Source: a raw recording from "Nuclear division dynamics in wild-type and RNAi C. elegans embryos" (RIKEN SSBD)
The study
A collection of 3D time-lapse recordings of early C. elegans embryos, either wild type (N2) or with one gene silenced by RNAi, made to measure nuclear division dynamics. The record lists four R08D7.1 RNAi movies and four wild-type ones.

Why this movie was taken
It is one recording of the R08D7.1 RNAi set, not chosen for what it shows, so it may be uneventful. Imaging is label-free DIC: no fluorescent marker, and grey levels are optical contrast. The six panels are six focal planes of the same embryo, 3.5 µm apart, in reading order; a nucleus can pass from one panel to the next, and one seen in two panels may be the same nucleus. Scale 0.158 µm per pixel. There are 180 frames, 40 s apart, from 0 to 119.3 min; time since fertilisation is not recorded, and anterior is not marked. Each frame was shrunk and divided by its median brightness, so overall brightness changes over time cannot be interpreted. 28 frames are missing and appear black; these are gaps in the copy, not events.

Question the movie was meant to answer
When and where do nuclei divide in an early embryo after R08D7.1 is silenced, and does this differ from wild type?

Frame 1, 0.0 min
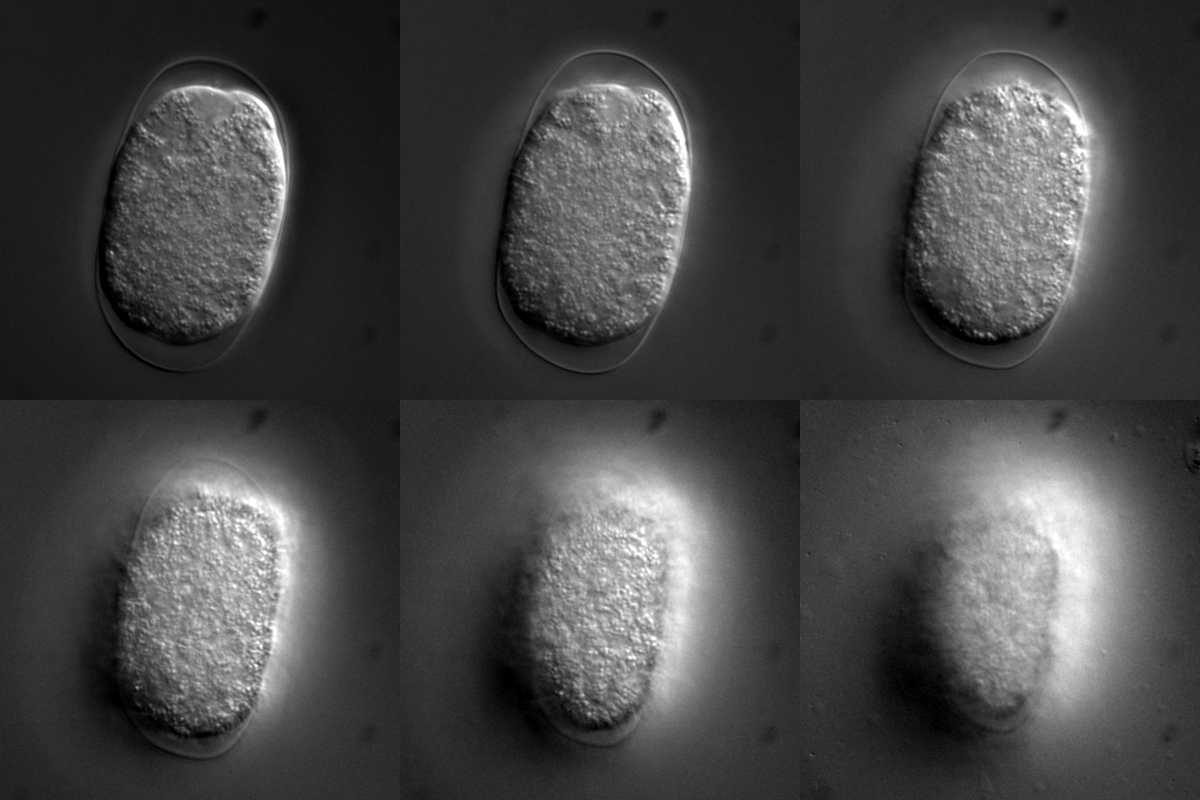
This is a C. elegans zygote, a single large cell packed with yolk granules inside its eggshell. In DIC, nuclei and spindles show up as smooth areas because they exclude those granules. Normally the fertilised oocyte finishes meiosis and extrudes polar bodies, usually at the future anterior. The sperm's centrosomes then help polarise the cortex, the two pronuclei grow and meet, and a spindle pulled toward the posterior divides the cell into a larger AB and a smaller P1, whose descendants divide on different schedules. RNAi against R08D7.1 depletes its transcript, and the recording asks whether the timing or position of these divisions changes.

The embryo is still one cell: no furrow or internal boundary crosses the granular cytoplasm in any plane, and no pair of round pronuclei is evident. A granule-poor patch lies beneath a shallow notch in the cortex at the upper end, sharpest in the first plane. It is probably the site of the maternal chromosomes, either a late meiotic spindle or a newly forming oocyte pronucleus, which would tentatively make that end anterior. An early cortical ruffle could also cause the notch. The zygote therefore seems to be in late meiosis or just past it, and nothing yet can be attributed to the RNAi.

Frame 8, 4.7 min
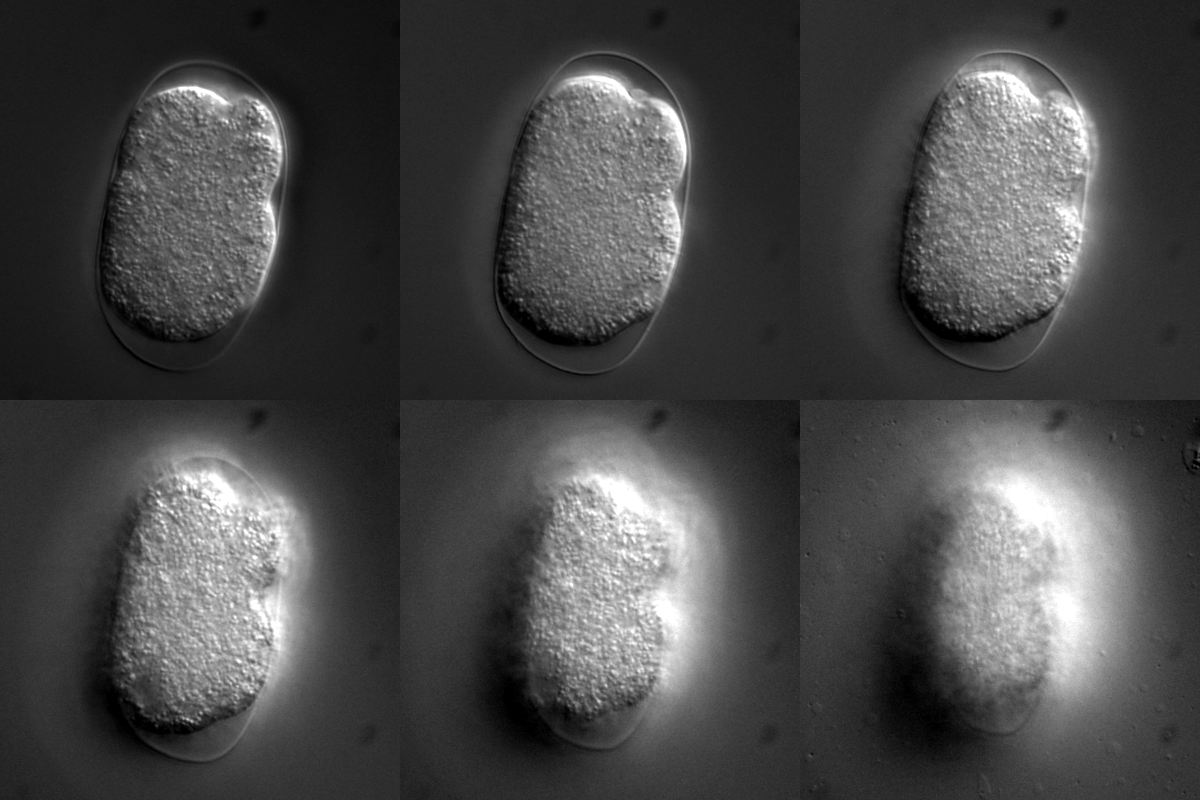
The zygote's cortex has become strongly contractile. Over the first few minutes its outline shows only fine irregularities and a small shifting dent near the lower end. By 4.0 min a notch forms at the upper end and an indentation starts on one flank, and both are deep by 4.7 min. The flank indentation spans several focal planes, so the surface really is folding inward.

In wild-type zygotes, such ruffles come from RHO-1-driven pulses of non-muscle myosin (NMY-2) and actin after meiosis. Contractility then falls near the sperm centrosomes, and the posterior cortex smooths. Here the lower end is now relatively smooth, which fits it being posterior, but only tentatively. The one-sided fold could be a ruffle or an early pseudocleavage furrow. Cytokinesis is unlikely, as no spindle is evident.

The first shallow notch soon flattens, but a granule-poor cap stays beneath the upper cortex at 2.0 min, and a small body sits on the surface there and then in the new notch. It is probably a polar body, which would make this the maternal chromosomes' site and the likely anterior. No distinct pronuclei are visible, and no RNAi effect can be identified.

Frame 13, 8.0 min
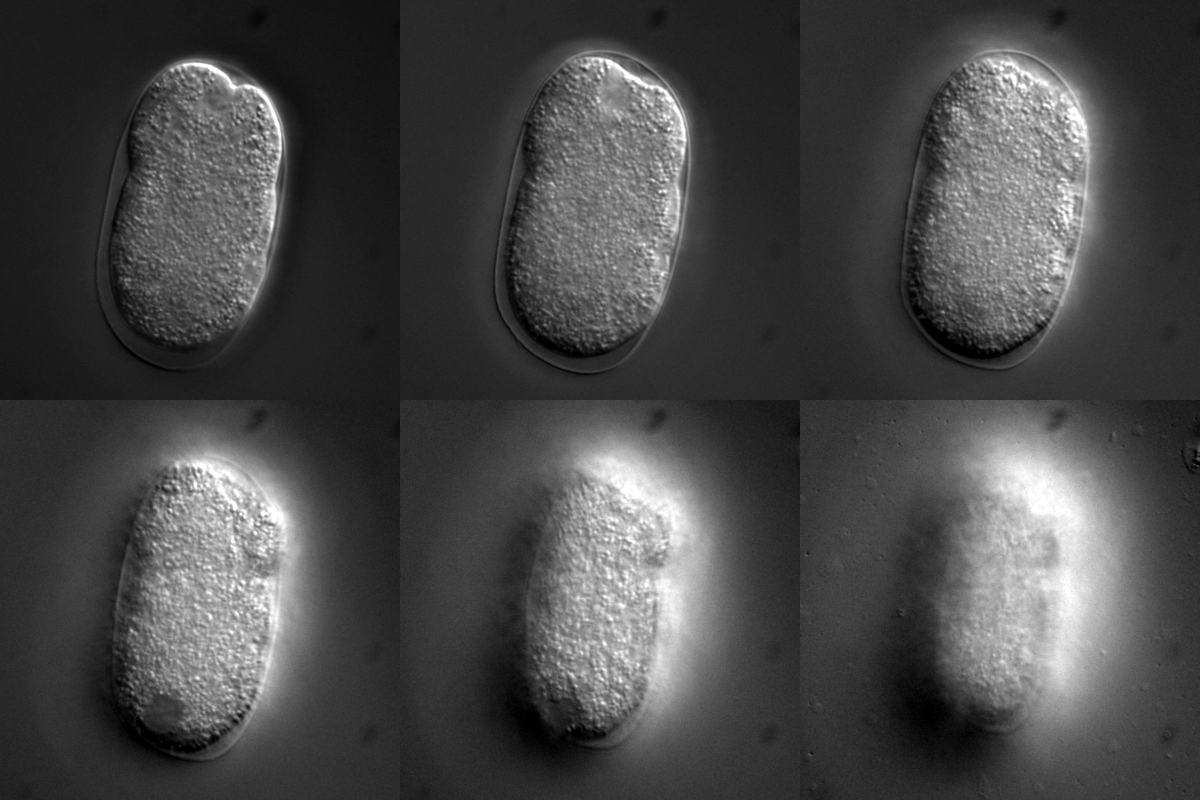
The zygote's first constriction has relaxed, and its two pronuclei are now becoming visible at opposite ends. The one-sided fold deepened and gained a partner on the other flank, narrowing the cell at 6.0–6.7 min. By 8.0 min it has largely relaxed, leaving shallow dents and no dividing membrane. This regression without a spindle argues against failed cytokinesis and fits a strong cortical ruffle or the start of pseudocleavage. In wild type, a pseudocleavage furrow forms where the contractile anterior actomyosin cortex meets the relaxed posterior cortex.

A smooth, yolk-free disc near the lower end, faint by 6.7 min and clear at 8.0 min, is probably the sperm pronucleus. A smaller clear patch beneath the upper notch, in a different focal plane, is probably the oocyte pronucleus, forming where the granule-poor cap and presumed polar body were. Their positions strengthen the reading of the lower end as posterior. The pronuclei have not yet met, and this sequence looks normal so far.

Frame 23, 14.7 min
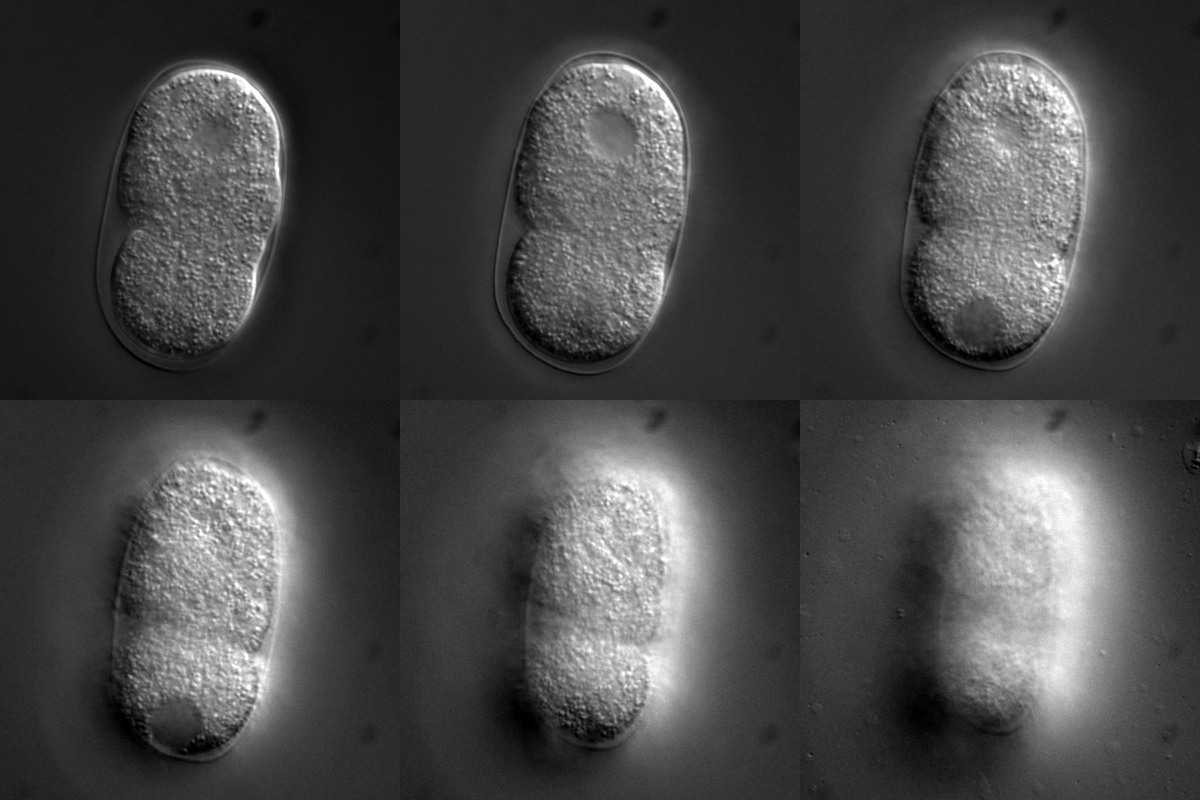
The zygote is growing its two pronuclei while a new cortical constriction builds between them. Both clear discs enlarge, which in other work reflects nuclear import and chromatin decondensation as DNA replication proceeds. The oocyte pronucleus has left the upper cortex and lies slightly deeper in the cytoplasm, while the sperm pronucleus stays near the lower end but now also appears one focal plane nearer to it. They remain far apart, so the long, microtubule-dependent part of migration has yet to occur.

The furrows at about 10 min sit in the upper half and largely relax. From 13.3 min a deeper constriction forms below mid-length, strongest on one flank, while the anterior outline smooths. This is probably the main pseudocleavage furrow, and the folds before it were probably ruffles. With both pronuclei intact, it is not cytokinesis. Nothing yet points to an RNAi effect.

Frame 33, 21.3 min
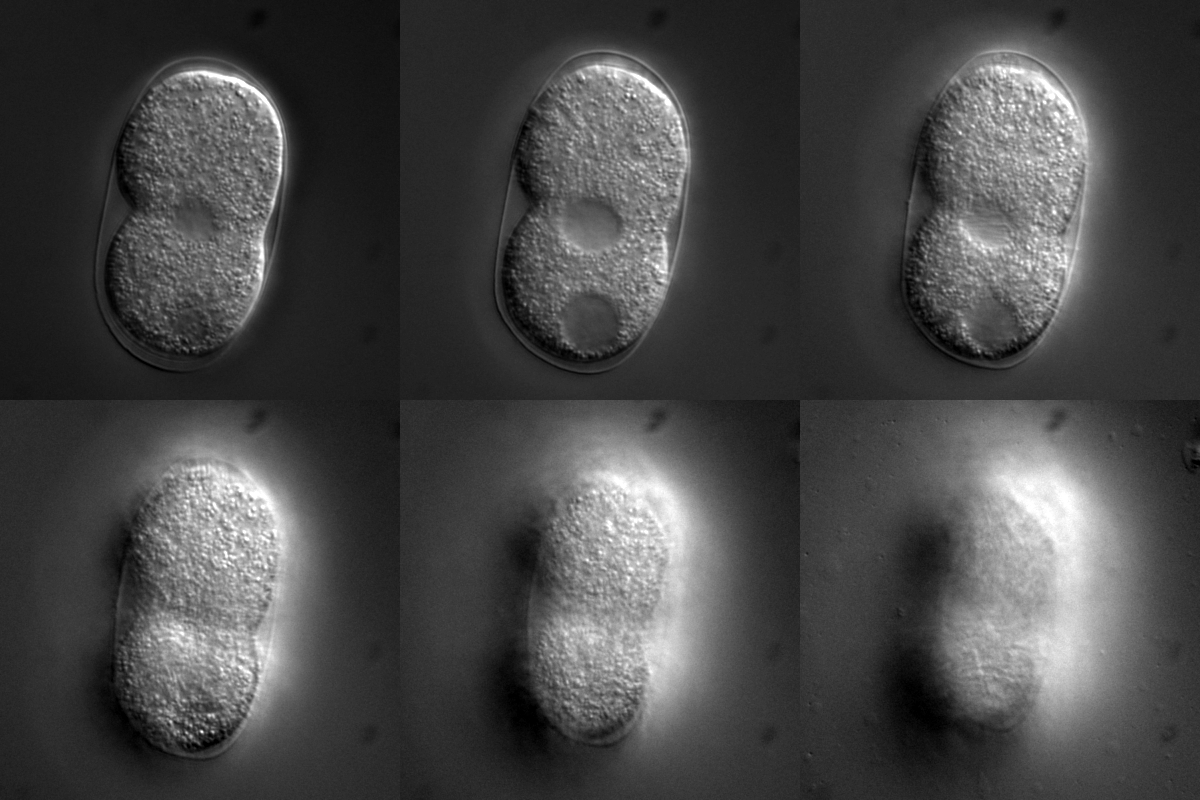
The oocyte pronucleus is now in its long migration toward the sperm pronucleus, and it speeds up as it goes. It drifts slowly until about 18 min, then accelerates and sits at the constricted waist by 21.3 min. In wild type, dynein carries it along microtubules from the sperm centrosomes, and the same slow-then-fast profile is known, so the machinery appears to work here. The pronucleus is now wider across the embryo than along it, probably from pulling forces or cytoplasmic resistance.

The sperm pronucleus stays near the posterior end but shifts through depth, leaving the fourth plane for the second, where both pronuclei are now sharp. A granule-poor area between it and the oncoming pronucleus may be part of its aster.

The pseudocleavage furrow deepened on both flanks, peaked near 18 min and is partly relaxing, with no membrane across the waist. The pronuclei have not met, and migration shows no obvious RNAi effect.

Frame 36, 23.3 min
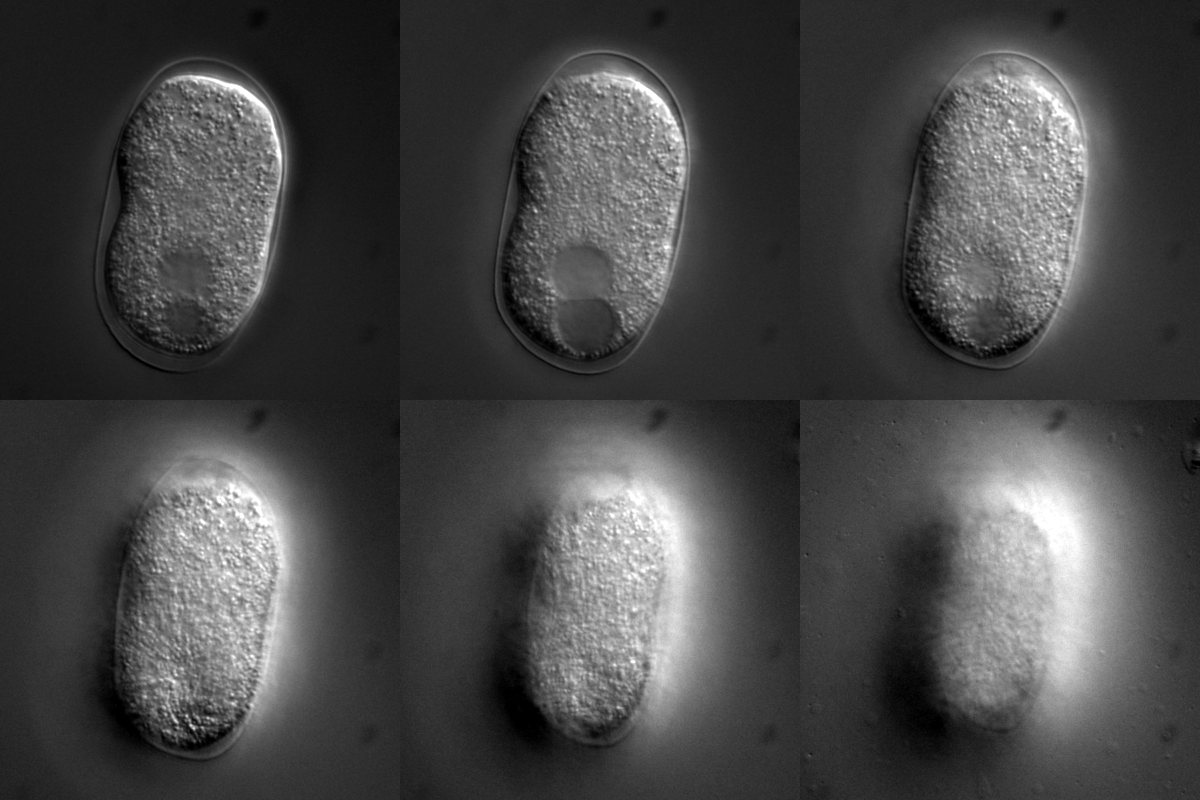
The zygote's two pronuclei have met in the posterior, ending the oocyte pronucleus's long migration. The oocyte pronucleus covers most of the remaining distance by 22.0 min, then slows and lies against the sperm pronucleus by 22.7 min. It stays there at 23.3 min, with a distinct boundary between the two discs in the second plane. The sperm pronucleus hardly moves along the embryo, so nearly all the closing is done by its partner, as expected if dynein draws the oocyte pronucleus toward centrosomes beside the sperm pronucleus. Its oval shape also becomes rounder, probably as it leaves the narrow waist and pulling eases.

Pseudocleavage is ending as cortical tension falls: the constriction opens quickly on both flanks, leaving one shallow dent. Relaxation with both pronuclei intact confirms that this was not cytokinesis.

The pronuclei remain separate and have not begun moving to the cell centre, and no spindle is visible. Meeting in the posterior is normal in wild type, so there is still no clear RNAi effect.

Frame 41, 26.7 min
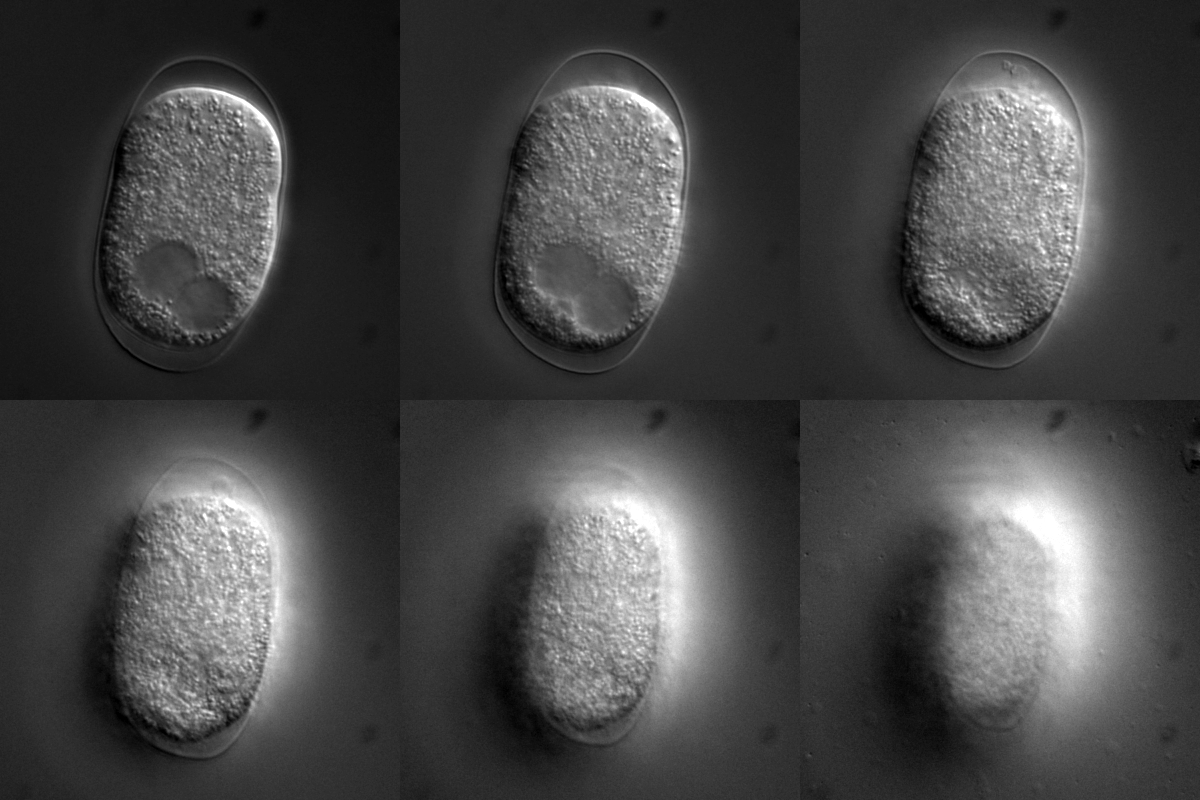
The zygote is turning its paired pronuclei, the step that brings the future spindle into line with the embryo's long axis. At 23.3 min the two pronuclei are stacked along that axis. The line between them has swung by roughly 45° at 26.7 min, fastest over the first minute or so. In wild type, the centrosomes sit beside the junction between the pronuclei, and dynein pulling on astral microtubules rotates and centres the whole complex. That is probably at work here, though the centrosomes cannot be resolved. Centring has barely begun: the pair moves only slightly forward and is still posterior.

The pair has also shifted in depth toward the first plane, where the boundary between the pronuclei remains sharp. Its fading in the second plane is therefore probably tilt, not envelope breakdown.

The cortex has smoothed as the pseudocleavage constriction disappears, and the cell has pulled back from the shell, mainly at the upper end. A small body in that gap is probably a polar body, supporting that end as anterior. No RNAi effect is evident.

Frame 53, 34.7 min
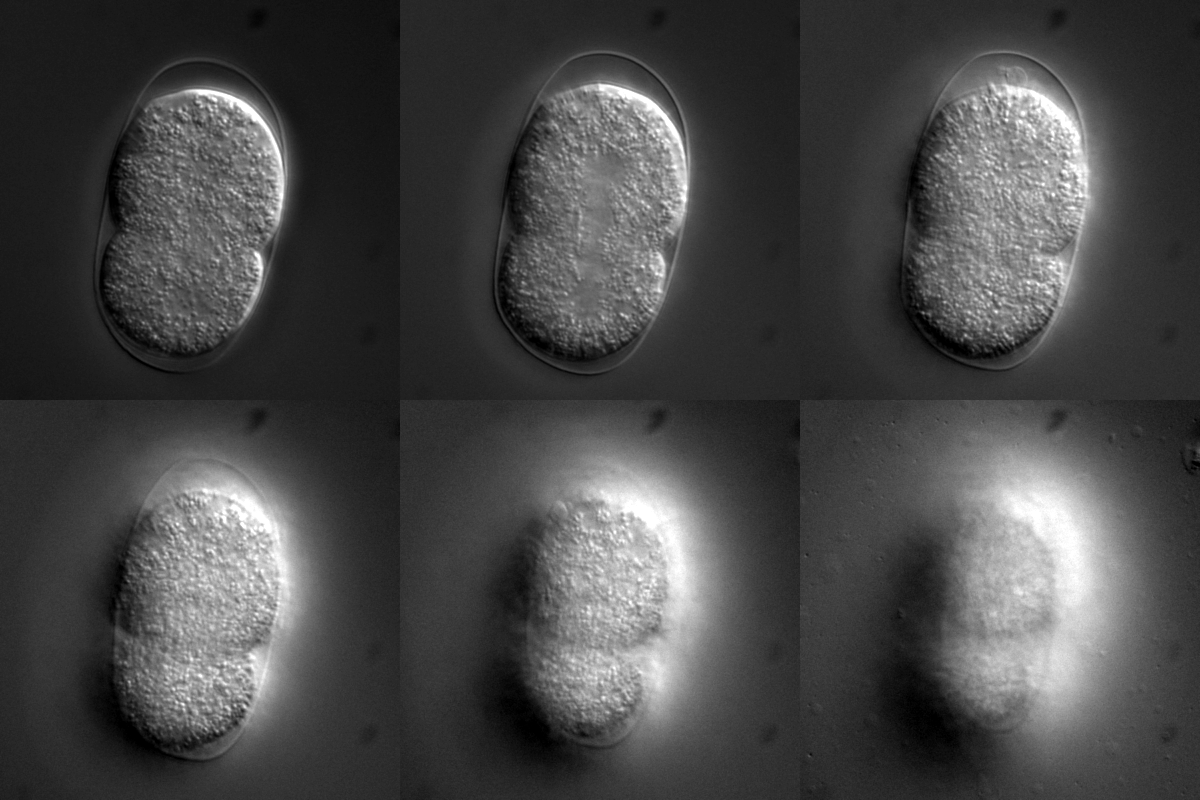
The zygote has entered its first mitosis and is now dividing unequally. The paired pronuclei lose their shared boundary and sharp outline from 28.0 min and dwindle to a faint patch that stays posterior, roughly 80% of the way along the cell, until 31.3 min, which fits envelope breakdown. Only then does the yolk-free area move forward: it is near two-thirds of the length at 32.0 min, and by 33.3 min it is closer to the middle and elongated along the axis, marking the spindle. By 34.7 min clear areas at both ends, probably the asters with their separating chromosomes, are joined by a narrow axial band.

Furrows on both flanks, absent at 33.3 min, are now deep. Unlike pseudocleavage, they cross a spindle, so this is cytokinesis, though the second plane shows no complete membrane yet. The furrow lies about 60% from the anterior end, predicting a larger AB and smaller P1, as posterior-biased cortical pulling produces in wild type.

The pronuclei therefore do not centre before breakdown. In two wild-type embryos and three other R08D7.1 embryos of this study, the pair lies near mid-cell, at about 45–55% of length, just before it breaks down. Weak cytoplasmic pulling by dynein could cause the lapse, as in dynactin mutants (PMC5552355). Because the other depleted embryos centre normally, it is not a consistent R08D7.1 effect.

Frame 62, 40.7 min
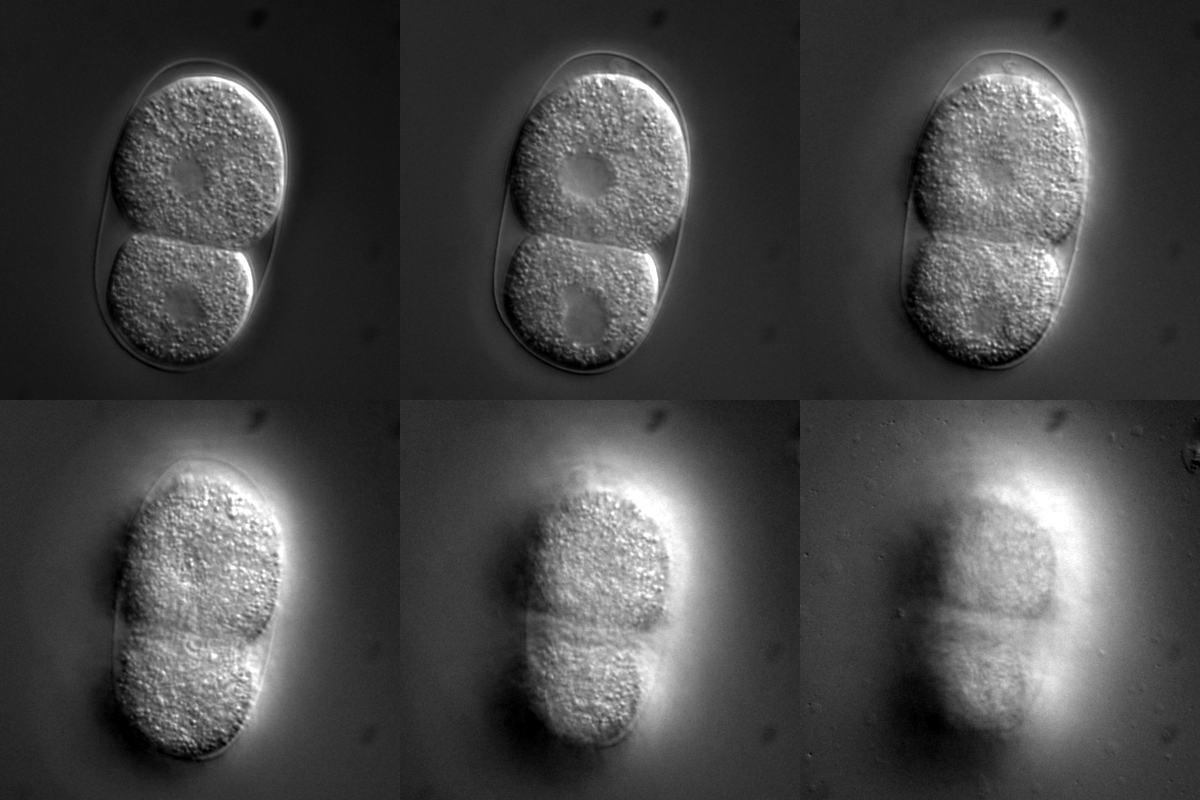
The embryo has completed its first division and both daughters are back in interphase. A boundary spans the cell by 36.0 min, barely two minutes after furrowing began, and it persists, so cytokinesis succeeded. AB takes up roughly 56% of the cells' combined length and P1 the rest, confirming the predicted asymmetry.

Each daughter rebuilds its nucleus as envelope forms around the decondensing chromosomes. P1 shows irregular clear patches at 36.0 min and a distinct nucleus by 37.3 min. AB's nucleus becomes clear by 38.7 min, close to the new boundary, then moves anteriorly to near mid-cell by 40.7 min and rounds up. P1's nucleus moves away from the boundary too, toward the posterior, and is briefly elongated at 40.0 min. Dynein-driven centring by the centrosomes probably moves both nuclei, but no centrosome is resolved.

AB has also expanded into the anterior shell gap. Neither daughter has entered mitosis, so their division asynchrony cannot yet be judged, and no RNAi effect is evident.

